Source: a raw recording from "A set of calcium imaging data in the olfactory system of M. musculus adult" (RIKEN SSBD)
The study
In vivo two-photon GCaMP imaging of olfactory sensory neuron cell bodies, their axon terminals in glomeruli, and mitral/tufted cell dendrites and cell bodies. The collection was made to compare activity during nasal airflow (natural breathing, artificial sniffing or continuous flow) and during odors at several dilutions.

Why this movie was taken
It is one recording of many, an odor trial with benzaldehyde 1:2000 (inferred from the file label) in olfactory bulb glomeruli of a living mouse; the signal is inferred to be from mitral/tufted cell dendrites. Artificial sniffing, one cycle per 0.6 s (inferred). GCaMP variant and genotype are not recorded. Both panels show the same 425 x 32 µm strip, 0.66 µm per pixel. Top: gray fluorescence, lightly smoothed. Bottom: dF/F against the mean of 36-41 s, blurred; black no change, red +30%, yellow +80%, white +150% or more, blue -25%, cyan -50%. 327 frames, 0.086 s apart, each the mean of 2 scans, covering 36.0-63.9 s of a 70 s recording. Stimulus times are not recorded; onset near 43 s is inferred from other sampled trials of the series, offset unknown. No motion or bleaching correction.

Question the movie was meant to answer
Does glomerular calcium signal change around odor delivery, where in the strip, and does it vary with the sniff cycle?

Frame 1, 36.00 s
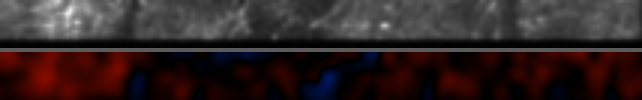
The strip crosses the glomerular layer of a living mouse's olfactory bulb, where sensory axons carrying the same odorant receptor converge on a glomerulus and release glutamate onto the tufted dendrites of its mitral and tufted cells. Calcium enters those dendrites when they are excited, through synaptic receptors and voltage-gated channels, and GCaMP, probably in these dendrites here, brightens. Periglomerular and short-axon cells feed inhibition back within and between glomeruli. Artificial sniffing draws air over the epithelium about every 0.6 s, and in other work airflow alone can drive some sensory neurons, because they are mechanosensitive as well as odor-sensitive (PMC7378796). The trial asks which glomeruli benzaldehyde recruits, and whether it adds to, reshapes or suppresses that sniff-locked rhythm.

For now the bulb is probably in its pre-odor state. Resting GCaMP fills mottled neuropil, brightest in what is probably a glomerulus at one end, set off from its neighbor by a narrow dark gap, perhaps a vessel or glomerular border. That bright neuropil sits modestly above its own baseline average, by about 10% (up to about 15% in places), while the rest shows weak, patchy rises and a few small dips. The excess could be one sniff's response or spontaneous activity; a single frame cannot separate these from noise or slight tissue movement.

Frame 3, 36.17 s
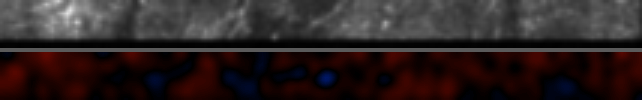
The end glomerulus is probably relaxing from a brief shared excitation. Its excess over baseline holds near 10% through 36.09 s, then about halves to 5% at 36.17 s, leaving a weak, patchy rise like the rest of the strip. The rise covered most of this neuropil and was much weaker beyond the dark gap, as expected if tufted dendrites sharing one glomerulus receive common sensory input. Persistence across two frames makes pixel noise alone a less likely explanation than the first frame allowed.

As glutamate release wanes, channels close and calcium is buffered and pumped out. Periglomerular feedback may hasten this, but inhibition is not visible here. A fall of about 5% in under 0.1 s needs only part of the calcium to be cleared, so a slow indicator could follow it; slight movement or focus change may contribute, although the resting structure barely shifts. Elsewhere, small rises and dips mostly change place between frames and look like noise. The interval covers under a third of a sniff, so sniff-locking awaits a repeat about 0.6 s later.

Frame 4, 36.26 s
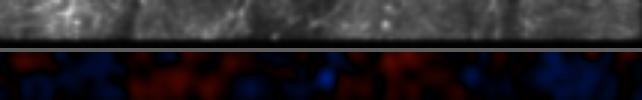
The end glomerulus keeps relaxing: its dendrites go from about 5% above their baseline average to about level, with a shallow dip on the side nearest the dark gap. A dip here need not mean inhibition. The 36-41 s reference probably averages several sniffs, so dendrites clearing calcium between bursts of input would fall below it. The step is as large as the one before it and exceeds the frame-to-frame flicker of about 2%, so this continued fall favors a decaying transient. Where it stops is not yet visible.

Neuropil toward the opposite end also slips slightly below baseline, while patches just beyond the dark gap and in mid-strip stay weakly above it. Glomeruli with different receptors can follow airflow at different phases, but differences this small could equally be noise or slight tissue movement. One small mid-strip dip holds its place across both frames; its cause is unclear. Nothing yet resembles an odor response.

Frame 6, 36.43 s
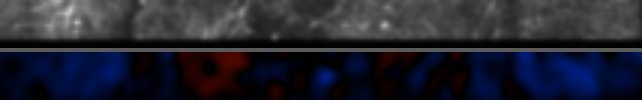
The end glomerulus relaxes past its average: its dendrites reach about 7% below it (10% in places) by 36.34 s, and stay there at 36.43 s. The dip fills most of the neuropil up to the dark gap, the same territory as the earlier excess, so the tufted dendrites probably share one rise and fall. The trough comes about 0.3 s after the excess, roughly half a sniff, as expected if airflow-driven glutamate release has lapsed and calcium is being cleared. Periglomerular inhibition could deepen it, but a return near 36.6-36.7 s is needed to support sniff-locking.

Neuropil at the opposite end sinks to its own trough in the same two frames, so both ends may be following one airflow cycle together. A patch beyond the dark gap stays weakly raised. Glomeruli may therefore differ in timing, and a uniform brightness drop is less likely, though the patch's changing outline is partly noise. The small mid-strip dip persists.

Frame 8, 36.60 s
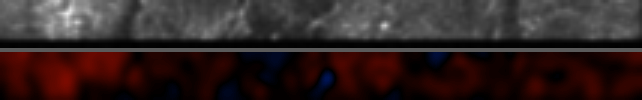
The end glomerulus is being excited again, close to when the next sniff should arrive. Its dendrites climb from below their baseline average to slightly above it by 36.51 s, then to roughly 10-15% above at 36.60 s, filling the same neuropil up to the dark gap. This return, about 0.5-0.6 s after the first excess, supports airflow-driven glutamate release opening channels for calcium entry on each sniff. One repeat is not yet a rhythm, and whether the rise has peaked is unknown.

Neuropil at the opposite end also recovers from its dip, but only to weakly above baseline, so the glomeruli may share the drive with different strengths. Because most of the strip brightens together, a small focus shift could contribute. The patch beyond the dark gap fades while its neighbors rise, which fits different timing but also noise. The small mid-strip dip shrinks but persists in dim tissue, where slight movement produces large fractional changes.

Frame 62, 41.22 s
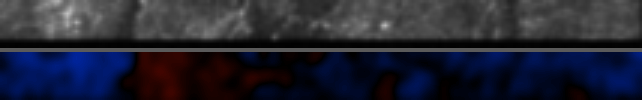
The glomeruli are still driven once per sniff, with no odor response yet. In the latest cycle the end glomerulus goes from about 10% below its average to about 6% above within roughly 0.17 s, holds briefly, then takes about 0.25 s to fall back. Trough to trough is about 0.6 s, matching the sniff period, and the cycles since 36 s have kept that period. This probably reflects airflow-driven glutamate release opening calcium channels quickly, then slower clearance by buffers and pumps, filtered by GCaMP kinetics.

Neuropil at the opposite end swings as strongly in this cycle, though over the whole baseline its swing is about two-thirds as large (about 6% against 9% either side of the mean). The two ends peak together, within about 0.03 s, so airflow seems to reach their receptors at much the same phase. The neuropil just beyond the dark gap stays near or above baseline while both ends dip; its cycle is very weak and about 0.2 s later. That argues against a uniform brightness change, and sniff-locked sideways movement is under 0.1 µm, though movement in depth remains possible. The mid-strip spot that was a dip becomes a weak rise, then fades, probably from slow movement.

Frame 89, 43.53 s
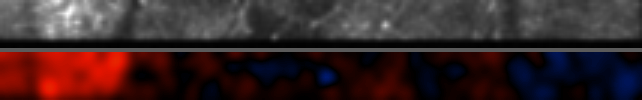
The end glomerulus has probably begun responding to benzaldehyde. Its dendrites complete one ordinary sniff cycle, climbing from a trough near 43.0 s to a weak peak at 43.27 s and slipping slightly below baseline by 43.45 s. Then, within a single frame, they jump to about 20-25% above it across the whole territory up to the dark gap. The previous airflow-driven rise began near 43.1 s, so the next was due around 43.7 s. This one comes early, in the falling phase, and is much steeper and larger than the rise before it.

Probably odor-activated axons sharing one receptor now release a synchronous burst of glutamate, opening calcium channels throughout their shared tufted dendrites. The glomerulus beyond the gap stays weakly raised, while the opposite end sinks toward its usual trough, arguing against a focus or brightness shift. Neither shows recruitment yet. The timing fits the inferred onset near 43 s, but with only one frame of this jump, a spontaneous burst remains possible.

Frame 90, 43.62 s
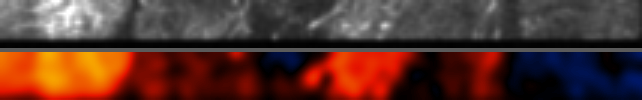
Benzaldehyde now appears to recruit a second glomerulus, about one frame (0.09 s) after the first. Mid-strip dendrites go from near baseline to roughly 35% above it, while the end glomerulus more than doubles its rise to about 50-55%. Continued growth and separate recruitment make the spontaneous burst I allowed for less likely. The lag could reflect lower receptor sensitivity, so that its axons reach firing threshold later as odor builds up, or a different position in the nose.

An oblique process at the mid-strip patch's edge brightens with it, perhaps a dendrite of the same mitral or tufted cells carrying the excitation. A smaller patch nearer the opposite end, around thin processes, also rises, more weakly.

The glomerulus beyond the gap gains only about 10%, and the opposite end stays below baseline, so recruitment is selective. That dip is no deeper than its usual trough, so it does not yet show lateral inhibition; its next airflow-driven rise is the test.

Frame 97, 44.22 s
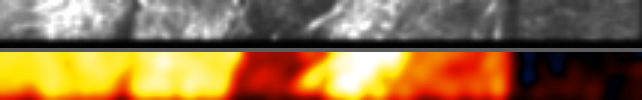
Benzaldehyde now drives four neighboring glomerular territories, each with its own timing. The glomerulus beyond the dark gap, which I described as gaining little, was only late: its dendrites climb from weakly raised to above 80% by 43.87 s and to about 120% near 44.13 s. The mid-strip dendrites rise to roughly 130%, with their brightest part at 150% or more. Neuropil between them and the thin processes stays weak until 43.87 s, then reaches 40-50% by 44.13 s. Staggered recruitment probably reflects differing receptor sensitivity or nasal access, though circuit delays could contribute.

The end glomerulus plateaus near 80-85%, sags to about 65% at 44.04 s and recovers to about 90% by 44.22 s. This renewed rise, about 0.6 s after the first, suggests odor input remains sniff-locked. The glomerulus beyond the gap and mid-strip show no comparable sag, so calcium may accumulate faster than it clears.

The opposite end rises to about 15% near 43.96 s, slightly more and later than its pre-odor peaks, then fades, so lateral inhibition has not abolished its sniff response. In another trial of this strip, stronger airflow alone drove it to about 50% at this time. A plain flow step is therefore a less likely cause of the selective pattern here.

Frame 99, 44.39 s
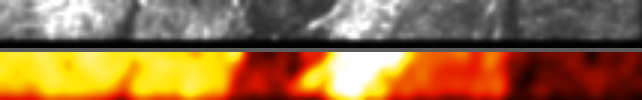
Benzaldehyde's drive is now diverging between glomeruli. The mid-strip dendrites keep gaining calcium, with more of their territory reaching the top of the display (150% or more), so any sniff modulation above that would be hidden. The glomerulus beyond the dark gap falls from about 115% to 90%, and the neuropil beside the thin processes slips slightly, while the end glomerulus holds near 90-95%. Glutamate release onto these dendrites probably peaks at different sniff phases, or some receptors or synapses are beginning to adapt; so brief a decline cannot separate these.

The opposite end rises from near baseline to roughly 10-15% above it by 44.39 s, about 0.4-0.5 s after its last peak, so its airflow rhythm continues. Lateral inhibition from its strongly active neighbors, if present, still does not silence it. Its trough looks shallower than before odor, perhaps from weak odor input or fluorescence scattered from nearby bright neuropil, but one cycle is too little to tell.

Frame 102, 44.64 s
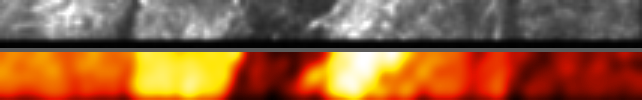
The end glomerulus is now riding the sniff rhythm on top of its odor response. Its dendrites hold near 80% until about 44.47 s, then fall to roughly 50% by 44.64 s, 0.6 s after the sag at 44.04 s. Benzaldehyde input probably lapses between sniffs, letting buffers and pumps lower calcium before the next burst of glutamate; whether it rebounds is the next test.

The glomerulus beyond the dark gap climbs back from about 90% to nearly 100%, so its easing was partly a sniff trough. This second peak is still below the first, near 120%, so adaptation or feedback inhibition may have begun. Because the end glomerulus's fall stops at the gap, a focus shift is unlikely. The neighbor's sensory input may last longer or arrive later in the sniff. Mid-strip dendrites lose some calcium from their peak, while neuropil beside them gains slightly, again suggesting separate timing.

The opposite end peaks at 20-25% near 44.5 s, 0.5-0.6 s after its last peak, then declines; weak odor input may add to its airflow drive, and there is no net suppression. Before odor both ends peaked together. Now the end glomerulus peaks at 44.30 s, about 0.2 s ahead, as if benzaldehyde excites its axons earlier in each sniff.

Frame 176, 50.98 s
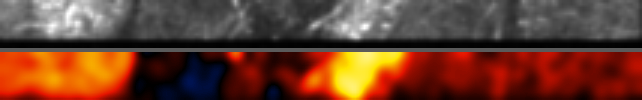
The glomeruli have diverged over about ten sniffs: one has lost its benzaldehyde response while others keep theirs. Dendrites of the glomerulus beyond the dark gap lost it quickly, falling from nearly 100% above baseline to about 45% by 45.5 s and 15-20% by 46.5 s, and now stay near baseline. Mid-strip was still above 100% at 46.5 s, so general loss of odor is unlikely. Receptor or synaptic adaptation, or inhibition within this glomerulus, fits better; in other mouse glomeruli, glutamate input itself often adapts over repeated sniffs, and differently between glomeruli (PMC8059884). A small spot at its far edge stays raised longer, perhaps another cell's process.

The end glomerulus follows the sniff strongly: it falls to about 20% at 50.63 s, then climbs to about 60% by 50.89 s. This swing is about twice its pre-odor one, so odor probably adds to each airflow burst. Mid-strip calcium stays high, cycling between about 55% and 80%, suggesting incomplete clearance. The opposite end now cycles around about 15-20% above its pre-odor level, so it is weakly recruited or receives scattered light. Its peak near 50.55 s follows the end glomerulus's by about 0.2 s, keeping the offset that appeared with odor and arguing against shared movement.

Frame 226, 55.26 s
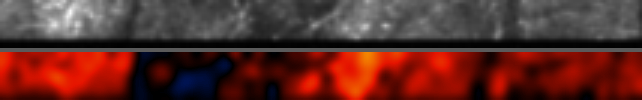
Mid-strip dendrites are losing their benzaldehyde response, while the sniff rhythm continues across most glomeruli. At matched sniff phase, about seven cycles apart, their calcium falls from around 80% above baseline to about 45%. It now cycles between roughly 20% and 45%, probably because weaker glutamate bursts let buffers and pumps catch up. Receptor adaptation or departing odor could explain this; feedback inhibition cannot be excluded. The end glomerulus changes less, still climbing from about 15% at 54.83 s to nearly 50% near 55.08 s, so bleaching or focus drift alone is unlikely.

Neuropil between mid-strip and the opposite end now rises to nearly 30% from 54.83 to 55.08 s, stronger than at 50.98 s, perhaps from late odor input. The opposite end stays raised, cycling around about 15%, and peaks at 54.66-54.74 s, still about 0.2 s after the end glomerulus's peak at 54.49 s. Their phase offset has held since the first odor sniffs, as expected if the odor sets when in each sniff the end glomerulus is driven. The glomerulus beyond the dark gap stays near baseline, with weak cycles up to about 10% and no recovered odor response.

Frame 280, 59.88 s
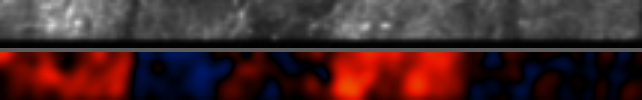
Near 55.5-56 s the strip switches abruptly, probably because benzaldehyde is turned off; a separate trial of increased airflow ends at a similar time. Mid-strip dendrites drop to about 12% at 55.86 s, then rebound within 0.4 s to 40% and reach about 65% at 57.3 s. The end glomerulus also rises again, peaking near 45-50% at 56.2-56.8 s. At the same switch, the glomerulus beyond the dark gap goes from slightly above baseline to about 5% below it and stays there, and the thin processes lose most of their response. Residual odor driving these receptors differently, release from inhibition, or a true offset response could explain the rebound; offset responses are known but rare in mouse glomeruli (PMC3578271).

Timing switches too. The end glomerulus and mid-strip now peak about 0.15-0.2 s earlier in the sniff than during odor, almost half a cycle from the end glomerulus's pre-odor phase, while the opposite end hardly moves. So sensory drive has been retimed, rather than simply weakened.

By 59.88 s the rebound is draining. The end glomerulus cycles between about 5% and 22%, mid-strip between about 17% and 31%, and the opposite end has lost most of its extra elevation. The below-baseline glomerulus need not be inhibited: withdrawn glutamate input or slow drift could also produce so small a dip.

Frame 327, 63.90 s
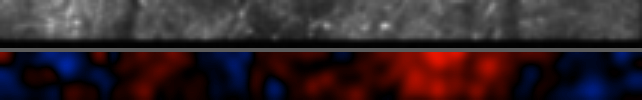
The large odor signals have gone, but the bulb has not returned to its pre-odor rhythm. The end glomerulus again swings around its baseline average, from about 7% above at 63.39 s to 11% below near 63.73 s, as strongly as before odor but at a different moment in the sniff. The opposite end peaks near 63.73 s, just as the end glomerulus reaches its trough, whereas before odor the two peaked together. The opposite end kept nearly its original timing, so it is the end glomerulus whose drive remains shifted by about half a cycle. Traces of benzaldehyde in the nasal lining, lasting receptor adaptation or altered inhibition could hold it there.

Mid-strip dendrites, at about 30% at their last peak, now stay between baseline and roughly 10%. Their benzaldehyde-driven glutamate input has probably ended and calcium has cleared, though slightly altered mid-strip texture means a focus change may contribute. The neuropil between mid-strip and the opposite end instead holds about 15-20% throughout the cycle with little sniff modulation, perhaps from lingering input or slow dendritic depolarization.

The glomerulus beyond the dark gap recovers from about 5% below baseline to at or weakly above it, so bleaching alone cannot explain its earlier dip. Recovery as its neighbors quieten fits relief from lateral inhibition, but also returning glutamate input or slow movement.

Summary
In each glomerulus, sensory axons carrying one odorant receptor release glutamate onto tufted dendrites, probably the source of this GCaMP signal. Calcium enters the excited dendrites and is then cleared by buffers and pumps. Before odor, airflow alone probably drove weak cycles of about 0.6 s, clearest in the end glomerulus (about 9% either side of its mean, 36.0-43.4 s), with both ends peaking together. At 43.53 s the end glomerulus jumped to 20-25% above baseline, probably recruited by benzaldehyde. Mid-strip followed at 43.62 s, and the glomerulus beyond the dark gap and the neuropil nearer the opposite end were strongly raised by 44.2 s. The brightest part of mid-strip exceeded 150%.

The responses then diverged. The glomerulus beyond the gap lost most of its response within about 2 s and was near baseline by 48 s. Mid-strip declined over many sniffs, and the end glomerulus kept a sniff-locked swing about twice its pre-odor size. The opposite end cycled around a level raised by about 15%. Near 55.5-56 s the pattern switched abruptly, probably at odor offset: mid-strip rebounded to about 65% at 57.3 s, the end glomerulus changed its sniff phase, and the glomerulus beyond the gap dipped slightly below baseline. By 63 s most signals were near baseline.

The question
The movie answers most of it. Calcium clearly rises near the inferred odor onset and selectively: strongly in the end glomerulus and mid-strip while the opposite end stays below baseline (43.62 s), then in other territories (44.22 s). In a separate trial of the same strip, increased airflow alone raised the two ends together, by about 50-65%, and mid-strip by less than 40%. The mid-strip-dominated pattern here is therefore unlikely to be only a flow step, although the end glomerulus responds to both. Signal also varies with the sniff cycle before, during and after odor. Early mid-strip peaks are partly hidden where the display saturates. Without odor and airflow records, exact latency, absolute sniff phase and offset time cannot be assigned, and one trial cannot prove that benzaldehyde is the cause.

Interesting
First, odor appears to retime the end glomerulus. Before odor it peaks with the opposite end; during odor it peaks about 0.2 s ahead; after about 55.6 s it moves a further 0.15 s earlier, nearly half a cycle from its original phase, and stays there to 63.9 s. The opposite end shifts by less than 0.1 s, and the two ends stay together throughout the airflow trial, so airflow strength alone is an unlikely cause. Odor-driven firing might begin sooner in the sniff than mechanical drive; in other work, mitral cells advance in phase when excited by odor (PMC7378796). Lasting adaptation or residual odor could hold the final shift. Confidence is high for the shift, low for its cause. Imaging axon terminals with airflow and odor recorded would show whether it starts in the nose.

Second, mid-strip calcium rebounds after the switch near 56 s, after falling to about 12%. An offset response, release from inhibition or residual odor could explain this. Confidence is high that it happened, since an abrupt retiming accompanies it, but low for the cause. Varying odor duration with valve times logged would test it.

Third, the glomerulus beyond the gap responds late, fades within a few sniffs while mid-strip stays high, dips to about 5% below baseline after 56 s and recovers as its neighbors quieten. Adaptation followed by lateral inhibition could do this, but in other work suppressed mitral/tufted calcium nearly always came with less glutamate input (PMC8059884). Slow drift could also mimic so small a dip. Confidence is moderate for the fade, low for inhibition. Imaging glutamate with calcium, and blocking GABA receptors locally, would separate these.

